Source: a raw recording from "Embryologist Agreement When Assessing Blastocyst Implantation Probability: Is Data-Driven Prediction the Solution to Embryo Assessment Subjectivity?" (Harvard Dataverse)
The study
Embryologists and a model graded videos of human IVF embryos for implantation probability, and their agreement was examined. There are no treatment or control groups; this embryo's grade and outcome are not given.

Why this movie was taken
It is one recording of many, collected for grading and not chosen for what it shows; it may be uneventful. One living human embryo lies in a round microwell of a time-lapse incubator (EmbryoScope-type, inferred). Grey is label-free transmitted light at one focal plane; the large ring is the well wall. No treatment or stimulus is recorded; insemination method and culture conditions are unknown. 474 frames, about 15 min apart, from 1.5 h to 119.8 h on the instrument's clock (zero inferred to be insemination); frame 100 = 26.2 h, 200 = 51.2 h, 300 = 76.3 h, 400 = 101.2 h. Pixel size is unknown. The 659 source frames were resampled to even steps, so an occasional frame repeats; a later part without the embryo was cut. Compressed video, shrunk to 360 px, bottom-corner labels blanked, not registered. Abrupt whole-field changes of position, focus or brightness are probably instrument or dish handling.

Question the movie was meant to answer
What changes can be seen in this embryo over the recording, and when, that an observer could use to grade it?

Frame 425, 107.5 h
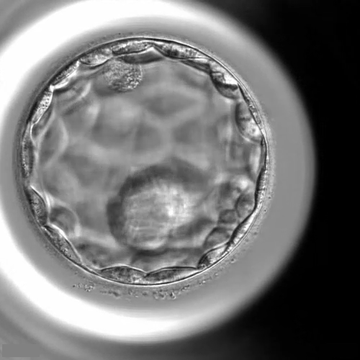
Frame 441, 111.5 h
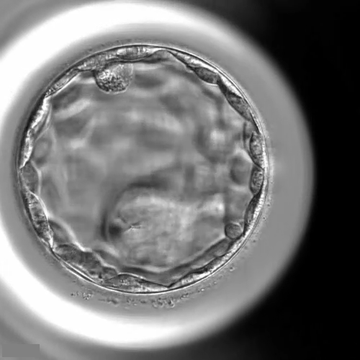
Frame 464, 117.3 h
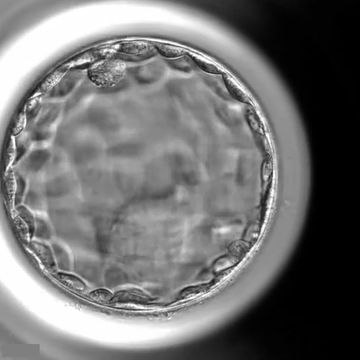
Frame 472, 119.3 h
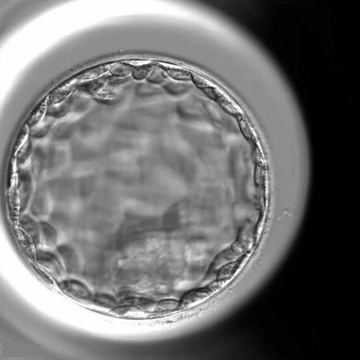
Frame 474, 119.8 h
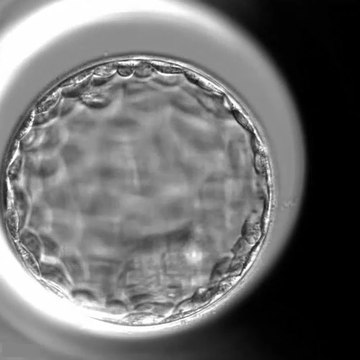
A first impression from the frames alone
Material appears outside one flank just before the first fluid loss and recurs there. Seen: a blurred bright patch lies outside the zona at 105.8 to 106.0 h with a bead nearby, immediately before the 5% drop at 106.3 h. A blurred cloud is on that flank during the collapse (from 108.8 h), and loose particles lie off it from 113.5 h to the end. Inference: a small gap out of the focal plane, natural or made during the probable handling at 73.5 h, could release fluid, fragments or a cell process. Cloud and contraction then would share a cause. No gap is visible, and floating debris stirred by the moving embryo would look similar.

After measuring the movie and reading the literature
Blurred material outside an expanded blastocyst's shell
In this one human embryo a blurred patch really appears just outside the shell around two of three fluid losses; it may be blebs squeezed out through an unseen opening or drifting debris, and nothing shows that it causes the shrinkage.

A human blastocyst swells, thins its shell (the zona), and often shrinks and refills before hatching. The first reader saw blurred material outside one flank and asked whether a hidden gap releases both material and fluid. The tests that would settle this (other focal planes, every original frame, the clinic log) cannot be run here, and the one test of attachment came out against a single fixed site.

The material is real. A weak bright patch marks the right rim at 105.5-106.0 h and 107.25-107.5 h (rim excess 1.6-1.9 against 1.1-1.4 before and between), though a second score that starts farther out finds only its dark crescent and a bead. A much stronger cloud is present in all 18 frames from 108.75 to 113.0 h, 3 to 14 times the control in its first hour, and particles in focus follow.

The timing does not establish a cause. Using the zona's own scale, a patch precedes two of three drops of 2.5% or more. It outlasted the first step at 105.75 h, was absent before a 1.7% fall at 104.5 h and a drop at 117.5 h, and absent in similarly expanded frames. The big cloud appears only after the main shrinkage has begun. Between 109.5 and 109.75 h it jumped 22 degrees while the zona turned 0.2, although dropped frames may exaggerate the suddenness.

In two of three other embryos from the deposit, vesicles are plainly seen outside the zona, one of them equally blurred; whether these go with contraction was not measured. A third gains a cut on day 3 and hatches through it. Our embryo was moved at 73.5 h, but no cut is visible afterwards in the one plane.

The best explanation is blebs or fragments squeezed through an unseen opening (about 50%), with drifting debris close behind (about 35%) and an optical effect third (about 15%). Origin and mechanism are untested. That an opening vents or drives the collapse is about 8%; collapse is common anyway, 37% in pooled human data.

The record does not mention this; the paper was not found openly. The nearest paper opened shows cytoplasm leaking and hatching starting through sperm-made gaps in mouse; expelled debris is known in human, and trophectoderm projections are cited for human blastocysts. Only the timing around contractions, in one embryo, is left as possibly new.

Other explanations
1. Loose debris at or near the zona, stirred by the embryo's size changes: about 35%. FOR: the 22 deg jump independent of the zona; a bead seen in one frame only; loose particles at the end; debris already at the lower zona. AGAINST: nothing seen approaching before 417; the cloud stays beside the zona for over 4 h; onset at peak expansion.
2. Focus or lensing at the rim, or a trophectoderm cell out of plane: about 15%, mainly for the weak 417-425 patch. FOR: it lies within the rim, near glare, and comes and goes between frames. AGAINST: at 431-433 the cloud reaches outside the zona into the medium.
3. Opening made at the 73.5 h handling (sub-case of the best explanation): about 10%. FOR: the embryo was reoriented between 288 and 289; XIYT_130 gains a cut between frames 270 and 275. AGAINST: no cut visible in the sampled frames 289-409, though only one plane was seen.
4. A fluid jet through a breach driving the collapse (a sub-case of the venting claim): under 5%. Water loss is invisible here, the cloud follows the start of the main shrinkage and lasts through re-expansion.

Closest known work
Nearest opened: PMC5911372 (passages), mouse: cytoplasm leaks through the sperm-made zona breach in pure water, and hatching starts slowly from such a gap. Same: little material through a small opening. Differs: mouse, opening shown, no link to collapse.
PMC8356461 (passages), human, EmbryoScope: expelled cells/debris; there left inside the zona and genotyped.
PMC6993169 (passages), human collapse by time-lapse, 17.4%; its reference list includes Gonzales 1996 on trophectoderm projections of bovine, equine and human blastocysts, and it cites Massip on collapse with the zona already broken (neither opened).
PMC10546075 (passages), pooled collapse incidence 37.0%, mechanism unclear; mentions Esbert 2017 on assisted hatching and collapse frequency (not opened).
PMC10310642 and PMC7169924: abstracts in search only.
Left as new: only the timing of such material around contractions in one embryo, unproven. The search was limited.

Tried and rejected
Could processing have made it? No averaging or projection was used. Lossy compression, shrinking and one focal plane can blur and hide objects, and 659 frames cut to 474 can make motion look more abrupt, so the 22 deg jump need not be one real step; repeats are excluded as cause. None of these easily makes a cloud for 18 frames, but they could affect the weak 417-425 patch. Failed or limited measures: gradient circle fits swapped zona edges and still supply centres for the polar score; first kymograph swamped by glare; edge trace failed, replaced by rim excess; polar score starts 10 px out; registration drifts, and small steps may be focus.

